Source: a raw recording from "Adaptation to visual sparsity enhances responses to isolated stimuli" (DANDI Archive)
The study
The authors image genetically targeted neurons of the motion-vision pathways in the optic lobe of living, head-fixed Drosophila viewing light and dark patterns. They ask how these cells adapt to stimulus sparsity, that is, whether contrast changes are rare and isolated or dense. The optic lobe has repeating columns, neighbours serving neighbouring points of the visual field, and ON (brightening) and OFF (darkening) pathways.

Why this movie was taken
It is one of many recordings of different cell types, collected to compare responses across stimuli; it was not chosen for what it shows. Mi1 neurons (ON-pathway medulla cells) express GCaMP6f (brighter = more calcium; listed genotype +;UASGC6f;R19F01) in a female, 2-7 days old. Top: fluorescence. Bottom: change from each pixel's clip median (grey none, white brighter, black dimmer). One plane, first minute (0-59.69 s) of 7 min; 4 raw frames averaged per frame, about 0.31 s apart at the stated 13 frames/s (the file also gives 3). Background subtracted, smoothed, contrast fixed; bleaching uncorrected. Stimulus identity and times, scale and orientation are not recorded. Paired black and white edges may be tissue motion; faint stripes, stray stimulus light.

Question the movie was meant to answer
Does Mi1 calcium change during visual stimulation, and if so where, when and in which direction?

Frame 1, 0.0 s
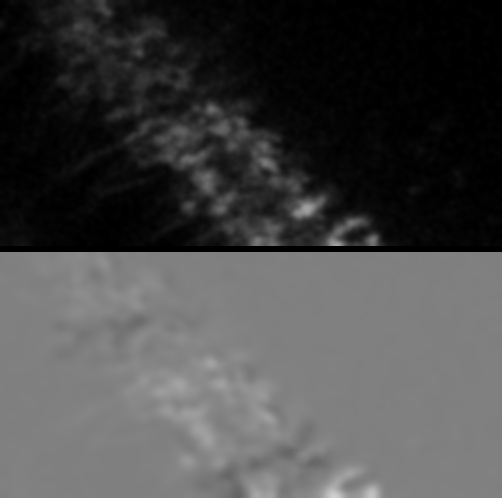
Mi1 neurons are columnar cells of the medulla, roughly one per column, so neighbouring cells report neighbouring points of the visual field. From other work, photoreceptors drive the lamina cell L1, whose glutamate inhibits Mi1. Brightening quiets L1 and helps release Mi1 from inhibition, so its calcium rises. L1 is not the only route: Mi1 still responds when its own glutamate receptor is removed, and GABA-gated inhibition also shapes its ON response (PMC6845231). Mi1 passes the ON signal to T4 motion detectors by acetylcholine. The recording asks how GCaMP6f in these cells follows contrast changes.

The Mi1 processes form an oblique band of neuropil. In its middle stretch, two rows of brighter varicosities flank a dimmer interior, probably separate arbor layers joined by thin neurites, although the layers cannot be named without orientation. Fine fibres leave one side, roughly along the column axis.

Calcium is already uneven. Much of the band sits above its clip median, strongest in the middle stretch and at the end cut by the frame edge, while two narrow strips crossing the band sit below it. These strips run roughly parallel to the fibres, as expected if one or a few columns were less active than their neighbours, perhaps seeing a darker part of a pattern. A single frame cannot establish this: unbleached indicator could raise the early signal, and slight tissue displacement could produce some of the paired edges.

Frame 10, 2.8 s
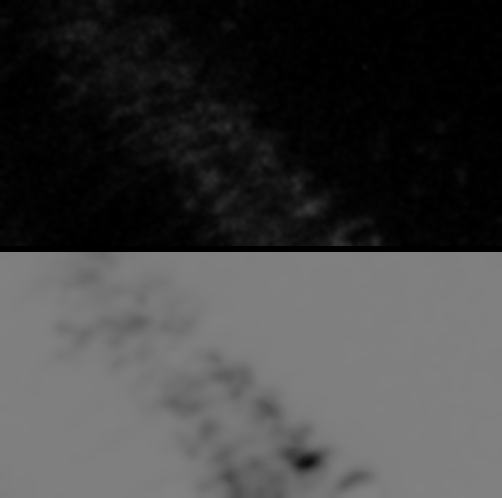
Mi1 calcium surges across nearly the whole visible band by 0.3 s, is already falling at 0.6 s, then collapses. Both varicosity rows and the fine fibres brighten together, so the rise spans several columns and more than one arbor compartment. This is what a widespread ON input would do by releasing many Mi1 cells from L1 inhibition, but without stimulus times that remains a guess.

The fall is not uniform. Columns toward the cut end of the band are already below their median by 0.9 s, while the middle stretch stays above it until about 1.2 s and the isolated varicosities at the very tip are still well above it at 0.9 s. By 2.5 s almost all the arbors are low, and they stay so at 2.8 s. The lag could reflect a pattern leaving neighbouring points at different times, or a stronger response taking longer to decay. The falling calcium probably combines clearance with renewed L1 inhibition or the end of a transient response; in other work Mi1 answers full-field light with a peak that sags to a plateau and is cut back by GABAergic C2 feedback (PMC13211874).

The rise before the fall argues against bleaching, and the tissue shift in these first frames is much smaller than a varicosity, too small to produce a band-wide rise.

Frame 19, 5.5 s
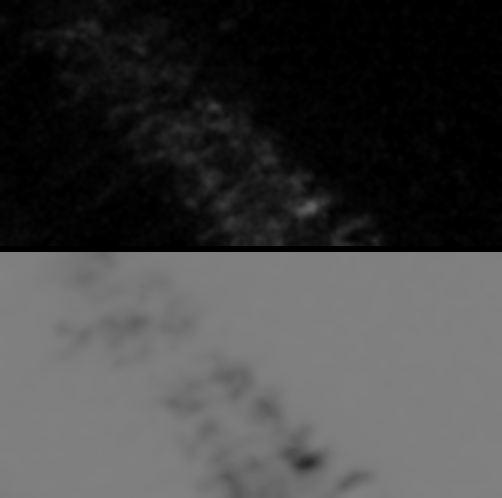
Mi1 cells fire a second calcium surge across nearly the whole band, so the first was not a one-off. Calcium stays low and flat until at least 3.7 s, then by 4.3 s both varicosity rows and the fine fibres are bright together. The return from a steady low level shows that bleaching did not cause the earlier fall. Near-simultaneous activation of many columns fits a repeated, widespread brightening that lifts L1 inhibition, though two surges cannot establish a stimulus period.

Calcium stays high at 4.6 s, drops by 4.9 s and is below median by 5.5 s, still slightly above its 2.8 s level in places. The decline probably mixes calcium clearance and indicator decay with renewed inhibition. Columns beyond the middle stretch, toward the dimmer end, rise least, and some are already below median at 4.9 s. Their weaker response could reflect less light contrast or fewer labelled processes in the plane. The brightest varicosity changes most in both directions, as expected when differences are not normalised to baseline.

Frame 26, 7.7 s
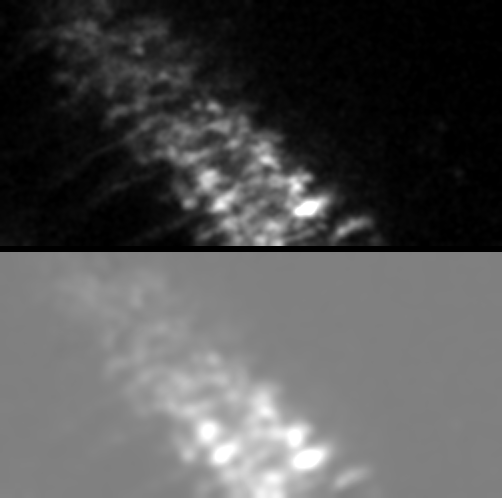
Mi1 calcium now rises as a travelling wave across the columns, unlike the nearly simultaneous second surge. The arbors stay low through 6.2 s and brighten faintly at 6.8 s. Calcium is above median only at the dimmer end by 7.1 s, then high there and in the middle stretch at 7.4 s, while the columns around the brightest varicosity are still low. By 7.7 s those columns are strongly active and the dimmer end is fading.

Because neighbouring columns see neighbouring points, this order is what a bright edge or bar crossing the visual field would produce, releasing successive Mi1 cells from L1 inhibition. Sequential local flashes could do the same. Within the middle columns, both varicosity rows and the fibres rise together, so the delay runs across columns rather than along each cell. The varicosities hold position, so tissue motion is an unlikely cause.

The dimmer end's strong response at 7.4 s weakens my earlier suggestion that sparse labelling limited its second surge; the stimulus there probably differed.

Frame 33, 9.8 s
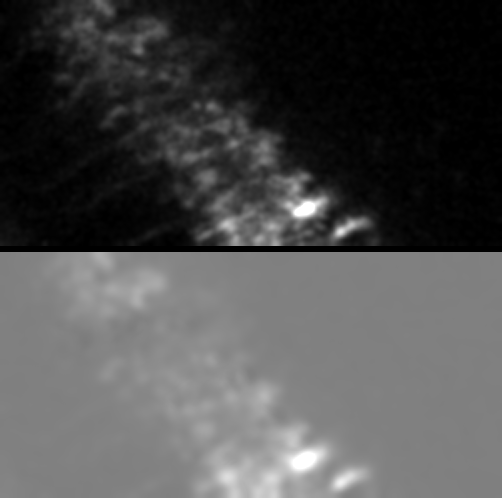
Mi1 activity breaks up into separate groups of columns instead of falling silent as it did after the first two surges. The wave's calcium drops sharply by 8.0 s and is weakest around 8.3 s, but the dimmer end is already rising again. By 8.6 s three groups are active: the dimmer end, the middle stretch and the columns around the brightest varicosity, with a narrow, less active gap between the last two. Both varicosity rows dim in this gap, so it follows columns and supports my opening reading of the crossing strips.

From 9.2 to 9.8 s the middle columns fade while those at the cut end strengthen, including the brightest varicosity and its isolated neighbour. The dimmer end stays raised. Alternating bright and dark bars drifting toward the cut end could produce this, each bright bar lifting L1 inhibition locally, but a changing patchwork would fit too. This shift is slower and less orderly than the wave, so continued motion remains a guess.

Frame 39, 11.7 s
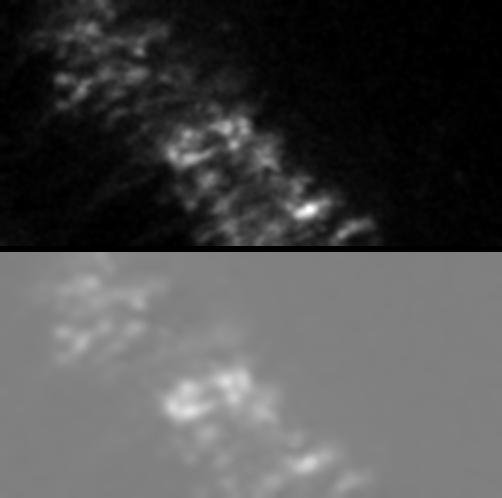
Mi1 columns now switch on and off in local groups, with little sign of an orderly sweep. The middle columns fade almost to median by 10.5 s, while those at the cut end stay strongly active. Middle calcium then rises abruptly by 10.8 s in both varicosity rows and stays high through 11.7 s. Over the same period the cut-end columns fall, reaching their lowest around 11.4 s. The brightest varicosity and its isolated neighbour partly recover by 11.7 s, while other cut-end arbors remain weak.

Activity at the dimmer end spreads into adjacent columns by 10.8 s, but a quiet strip still separates them from the middle. Activation therefore skips columns, which weakens my drifting-bar guess and favours a changing patchwork of bright and dark areas. Local brightening would lift L1 inhibition in one group while darkening restores it in another. The opposite changes in neighbouring groups rule out a single global drive, although lateral inhibition could sharpen the contrast.

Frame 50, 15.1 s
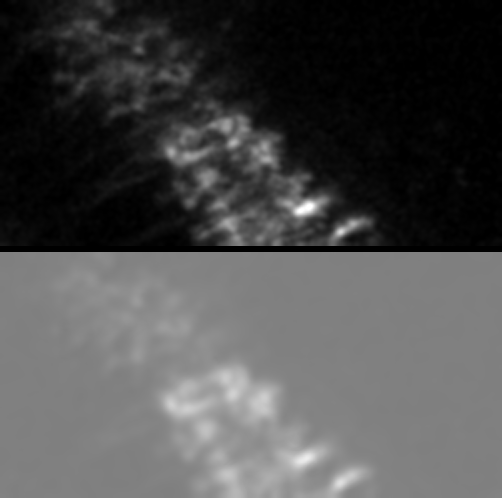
Mi1 calcium sweeps across the whole band from the cut end to the dimmer end, the reverse of the 7.7 s wave. The cut-end columns, already climbing at 12.6 s, surge together with the middle by 12.9 s in both varicosity rows, while the dimmer end eases and the strip beside it dips slightly below median. By 13.2 s the surge has crossed that strip and filled the dimmer end, which is the most active part by 13.5 s as the cut end fades. Onset takes about half a second to cross the band, as in the first wave. A bright edge or bar moving the other way over the same columns, lifting L1 inhibition from each in turn, would explain this. The isolated neighbour of the brightest varicosity breaks the order: it is high at 12.6 s, lower during the surge and high again by 13.8 s.

The formerly quiet columns are therefore labelled and responsive; their earlier silence probably reflected local input. The dimmer end then fades by 14.2 s, the cut end stays active through 14.5 s, and the middle columns rebound by 15.1 s as the cut-end arbors ease but remain well above median. These changing combinations still suggest local patches in addition to the sweep, although the stimulus remains unknown.

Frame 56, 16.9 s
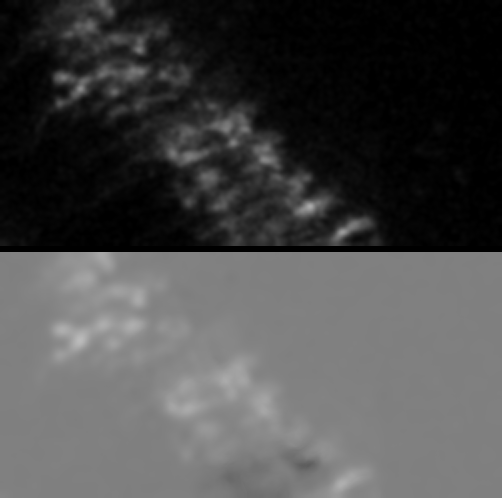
Mi1 activity shifts away from the cut-end columns. They fade slowly to 15.7 s, then drop abruptly to about median by 16.0 s and clearly below it by 16.3 s, and the brightest varicosity stays low through 16.9 s. The dimmer end meanwhile climbs and remains active. Such opposite changes fit local darkening renewing L1 inhibition at one end while brightening lifts it at the other. Below median need not mean below rest, because the median includes much active time.

The middle columns fade by 16.3 s, then those nearest the dimmer end rise sharply at 16.6 s, in a group with a clear limit. By 16.9 s they have eased while their neighbours toward the cut end brighten. This could be a short sweep, but the isolated neighbour of the brightest varicosity also recovers, skipping the quiet columns between. A patchwork with changing local contrast therefore still fits better than one moving edge.

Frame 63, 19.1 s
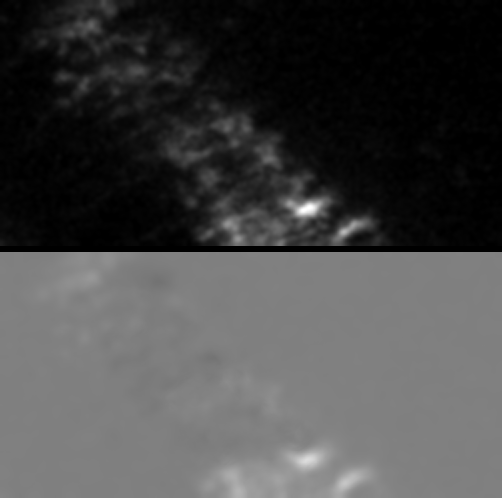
Mi1 activity moves to the cut-end columns and ends up almost confined there. The brightest varicosity recovers from below median at 16.9 s to clearly active by 17.2 s, and the arbors beside it follow through 17.8 s as the middle columns nearest the dimmer end fade. After the middle activation at 16.6-16.9 s, this strengthens the case for a short sweep toward the cut end. The isolated neighbour breaks the order, however: it was active first, weakens by 17.8 s and is strong again at 18.5 s.

By 18.5 s three groups are active, at the far dimmer end, in part of the middle and at the cut end, separated by quieter columns. The first two collapse nearly to median by 19.1 s, while the cut end remains high. A patchwork stimulus still explains this best, probably with L1 inhibition returning to most columns while continued brightening or slow calcium clearance keeps the cut end high.

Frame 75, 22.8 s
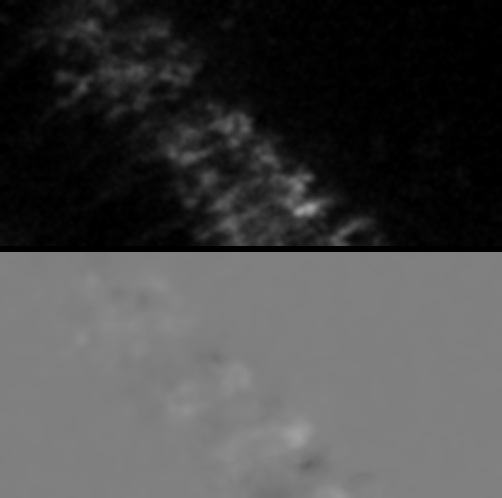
Mi1 calcium sweeps from the dimmer end to the cut end again, then shuts down in the same order. At 19.4 s the cut end is the most active part. By 19.7 s the dimmer end, the formerly quiet strip and the nearer middle columns surge with their fibres, while the cut-end columns ease. By 20.0 s the surge has reached the remaining middle columns and the cut end, where the brightest varicosity peaks, and the dimmer end is fading. By 20.3 s the dimmer end is already below median, while the middle and cut end remain high. Almost the whole band is low by 20.9 s and stays low at 21.5 s.

A bright edge or bar crossing the columns and lifting L1 inhibition in turn would do this. The direction and pace match the 7.7 s wave, with the opposite sweep at 13.2 s between them, so one element crossing in alternate directions is possible. Because the cut end falls from peak to below median within about 0.9 s, the slow clearance I suggested at 19.1 s is less likely than continued input.

A weaker, broad rise at 22.2 s largely fades by 22.8 s, leaving modest activity in the middle and beside the brightest varicosity, which is itself slightly below median; such a small paired difference could be tissue motion.

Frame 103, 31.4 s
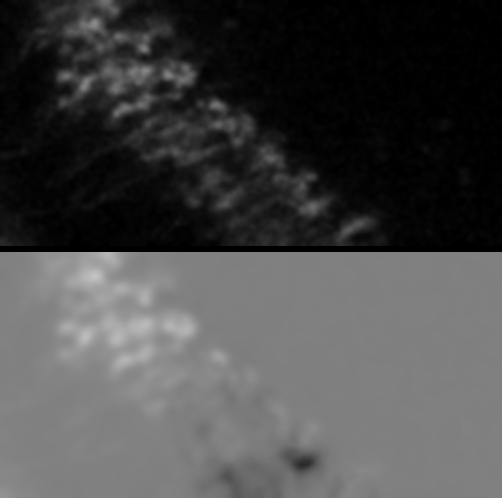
Mi1 calcium sweeps back from the cut end to the dimmer end, then the columns activate in separate blocks. By 25.2 s the cut-end columns, their isolated neighbour and the adjacent middle columns are active, while most of the dimmer end is low. By 25.5 s both varicosity rows and the fine fibres are high through the middle and into the dimmer end. By 25.8 s the dimmer end is the most active part, and the isolated neighbour, among the first to rise, is already below median. This repeats the direction and half-second pace of the 13.2 s sweep, with an opposite sweep between, as a bright edge or bar crossing in alternate directions would. Most columns are low by 26.5 s, consistent with L1 inhibition returning.

The cut-end columns then climb from 28.6 s to an intense peak at 29.2 s, again including the isolated neighbour, while the middle stays low. By 30.2 s they have faded and a narrow middle group is active in both rows, probably one or a few columns. This handover is too slow and patchy for a sweep, so local patches brightening in turn explain it better.

At 31.4 s the dimmer end surges with its fibres, while the cut end is well below median. Earlier sweeps toward the cut end began this way.

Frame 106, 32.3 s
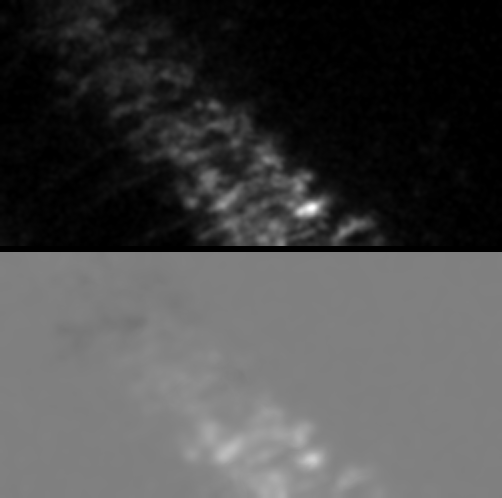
Mi1 calcium sweeps from the dimmer end to the cut end a third time, in the same order and at about the same pace as the 7.7 and 19.7 s waves. The dimmer end is already active at 31.4 s, and the middle columns surge by 31.7 s in both varicosity rows and the fibres. The brightest varicosity is then only beginning to rise and its isolated neighbour is slightly below median, but by 32.0 s both are active, the former intensely. It follows about 6 s after the reverse sweep near 25.5 s, so the two directions have alternated so far.

The columns also fade in order: the dimmer end nears median by 32.0 s and dips below by 32.3 s, while the cut end remains raised but declining. With no column group skipped, a bright edge or bar releasing successive Mi1 cells from L1 inhibition explains this better than a random patchwork. The decline could mark a bar's trailing edge or a transient ON response ending.

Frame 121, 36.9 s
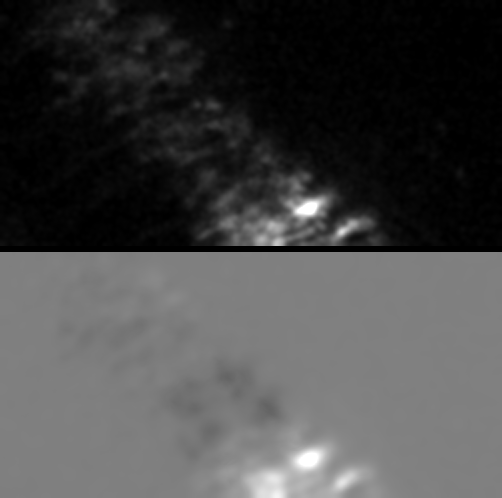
Mi1 activity at the cut end swings from suppressed to strongly active, while most of the middle columns stay low. After the sweep, calcium falls along the whole band by 33.2 s, and the brightest varicosity and arbors beside it remain well below median through 34.5 s. Middle columns nearer the dimmer end have risen modestly by then, so the low state is local, as darkening that keeps L1 inhibition on the cut-end columns would produce.

By 35.4 s those columns are intensely active, joined more strongly by the isolated neighbour at 36.3 s. They stay high at 36.9 s, with activity extending slightly toward the middle. At 36.3 s a narrow group on the dimmer-end side of the middle lights both varicosity rows, probably one or a few columns, and is gone by 36.9 s. Because the same indicator reports both, the cut end's longer activity probably reflects continued or repeated brightening rather than slow GCaMP6f decay. Separated columns active together again favour a patchwork over a moving edge.

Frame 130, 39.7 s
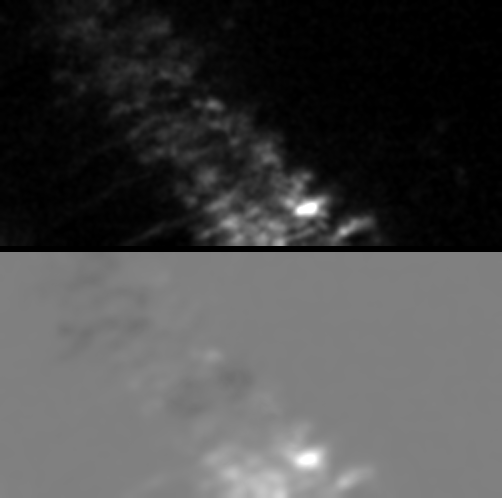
Mi1 calcium sweeps back from the cut end to the dimmer end, as it did near 13.2 and 25.5 s. At 37.2 s the cut-end and middle columns surge in both varicosity rows while the dimmer end is still slightly below median. By 37.5 s the dimmer end is strongly active with the fine fibres, and the cut end is fading. The brightest varicosity, already high at 36.9 s, rises only slightly further, but the arbors beside it climb steeply, so the earlier local activity did not prevent a response there. Onset takes about half a second to cross the band. A bright edge or bar moving toward the points seen by the dimmer end would lift L1 inhibition in this order.

The cut end shuts off first, reaching about median or below by 37.8 s while the other columns are still raised, and most of the band is at or below median by 38.2 s. After the 19.7 s sweep, in the other direction, the dimmer end fell first. Shutdown order therefore follows the direction of each sweep rather than being fixed by the cells.

Cut-end columns recover by 39.4 s and are strongly active at 39.7 s, with only weak middle activity, so local drive has returned there.

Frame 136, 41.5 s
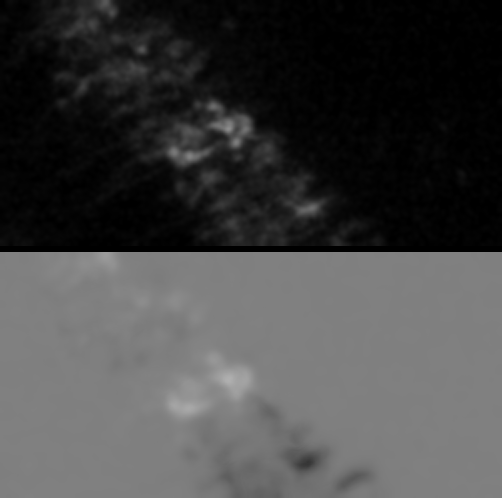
Mi1 activity passes from the cut-end columns to a narrow middle group. The cut end stays strongly active to 40.0 s, then declines through 40.6 s, reaches about its median by 40.9 s and is clearly below it at 41.2-41.5 s. This fall takes about a second, much like the shutdown after the 19.7 s sweep, so it may combine a fading ON response, calcium clearance and then L1 inhibition from local darkening. The isolated neighbour reaches median earlier, though it also had less signal to lose.

Columns between the dimmer end and the middle rise briefly at 40.0 s and fade by 40.9 s, before calcium rises at the far dimmer end.

The middle group was below median through 40.9 s, then jumps by 41.5 s in both varicosity rows, with the interior dimmer. The rows line up roughly along the fibres' axis, so these are probably two arbor layers of the same one or few Mi1 cells, released by a small bright patch.

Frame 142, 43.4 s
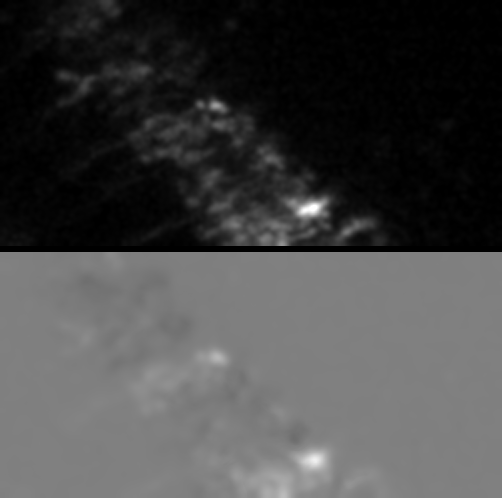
Mi1 activity passes from the middle group to adjacent columns and then also to the cut end, without a wave linking them. The middle group peaks at 41.8 s and fades over about a second. The adjacent columns on its dimmer-end side are strongly raised relative to their median by 41.8 s, in varicosities of both rows, hold to 42.8 s, dip at 43.1 s and recover by 43.4 s. Columns beyond these, toward the dimmer end, rise modestly by 42.2 s and are nearly back to median by 43.1 s.

The cut end stays below median through 42.5 s, then the brightest varicosity and arbors beside it jump by 42.8 s, the varicosity strongly, and hold through 43.4 s. A local bright patch lifting L1 inhibition there would do this. The isolated neighbour climbs only to about median at first and slightly above it later, so it probably sees a weaker or later contrast step.

The columns between middle and cut end never rise strongly, which favours separate patches over a moving edge. The abrupt onset and slower middle fade fit a fast calcium rise followed by clearance and GCaMP6f decay.

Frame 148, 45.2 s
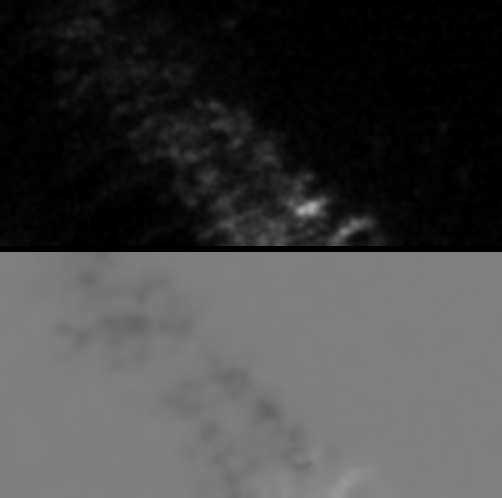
Mi1 calcium sweeps from the dimmer end to the cut end a fourth time, in the same order as the 7.7, 19.7 and 32.0 s waves. The dimmer end begins to rise by 43.7 s, when the adjacent middle columns are already high. By 44.0 s activity in both varicosity rows and the fibres has spread into the previously quiet columns toward the cut end. The cut end peaks by 44.3 s and its isolated neighbour rises by 44.6 s, while the dimmer end is already below median. Most columns are low by 45.2 s.

A bright edge or bar releasing successive Mi1 cells from L1 inhibition fits best. The cut end dips at 44.0 s before its second rise, as it did at 19.7 s, so darkening may arrive just ahead of the brightening, or active neighbours may suppress it laterally.

Sweeps in this direction have now come about 12 s apart, with opposite sweeps near 13.2, 25.5 and 37.2 s between them. A recurring stimulus element that alternates direction is therefore likely, and a random patchwork can explain only the local activity between sweeps.

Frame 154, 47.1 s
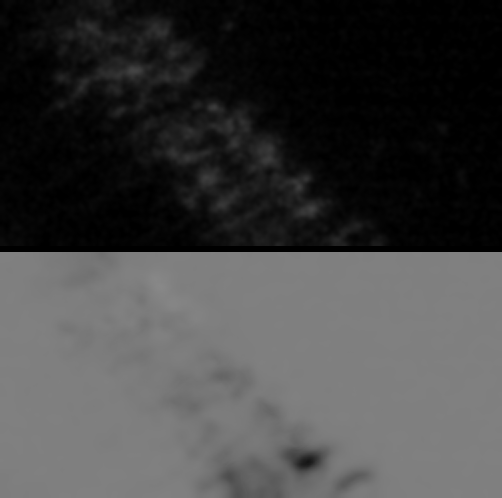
Mi1 calcium settles to a low level after this sweep, with the cut-end columns dropping last and furthest. The brightest varicosity, near its median at 45.2 s, falls clearly below by 45.5 s and reaches its low level by about 46.2 s. Its isolated neighbour passes from above median to below by 45.5 s. The drop slows as it proceeds, as expected if input ended and calcium clearance and GCaMP6f decay set the pace, with L1 inhibition perhaps renewed by darkening. The cut end then stays low through 47.1 s, much as it did after the 32.0 s sweep.

The dimmer end recovers first. Its columns climb from 46.5 s, reach about median at 46.8 s on the side nearest the middle, and slip back slightly by 47.1 s. Middle columns meanwhile creep up but remain at or below median. A weak, local brightening could explain this; the cut end does not follow, so this is not another sweep so far.

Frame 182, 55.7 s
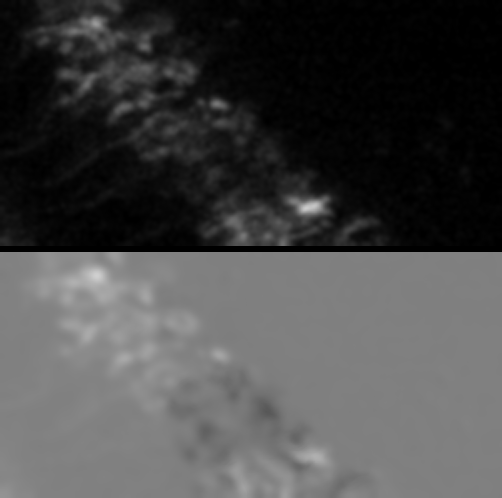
Mi1 calcium sweeps back from the cut end to the dimmer end, then returns to local activation. The cut end recovers from its low state to a first peak at 48.6 s and eases. By 49.5 s it surges again with the adjacent middle columns, by 49.8 s the rest of the middle and its fibres are high, and by 50.2 s the dimmer end is at its most active while the cut end falls and the isolated neighbour is below median. Most columns are at or below median by 50.8 s, consistent with L1 inhibition returning.

A group at the dimmer end activates at 52.3 s, joined by 52.9 s by middle columns in both rows, probably two bright patches, while the cut end stays suppressed. Both fade by 54.2 s. The cut end then peaks at 55.1 s with the middle low. By 55.7 s it is fading as the dimmer end and its fibres surge.

Dimmer-end onsets at about 7.1, 19.6, 31.4, 43.7 and now 55.7 s are spaced about 12 s apart, and the reverse sweeps near 12.8, 25.2, 37.1 and 49.4 s share that spacing. This strengthens the case for one recurring stimulus element that alternates direction, with differing local activity between. Another sweep toward the cut end may be starting, but most of the middle is still quiet.

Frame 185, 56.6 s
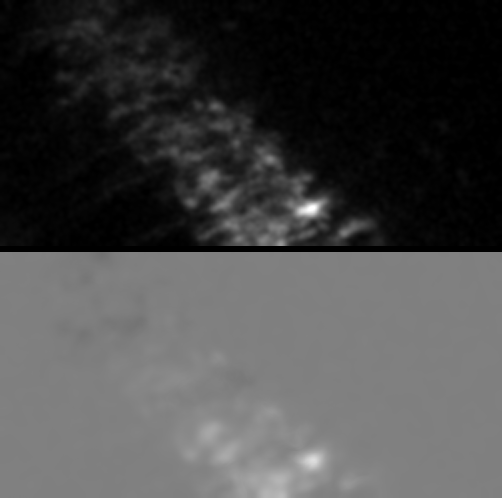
Mi1 calcium sweeps from the dimmer end to the cut end a fifth time, confirming the start suspected at 55.7 s. By 56.0 s both varicosity rows and the fine fibres surge through the previously quiet middle columns, while the isolated neighbour of the brightest varicosity is still below median. By 56.3 s the cut end peaks and that neighbour has risen, as the dimmer end fades. At 56.6 s the dimmer end is slightly below median and the cut end is still raised but declining.

The order and pace match the earlier sweeps in this direction, all about 12 s apart, and it follows the last reverse sweep by about 6.4 s. This sweep follows cut-end activity, whereas the first began with the arbors low, so the wave probably follows a recurring bright edge or bar lifting L1 inhibition rather than the columns' preceding activity. A spontaneous network rhythm is less likely, since it would have to reverse direction each time, but cannot be excluded from this movie without stimulus times.

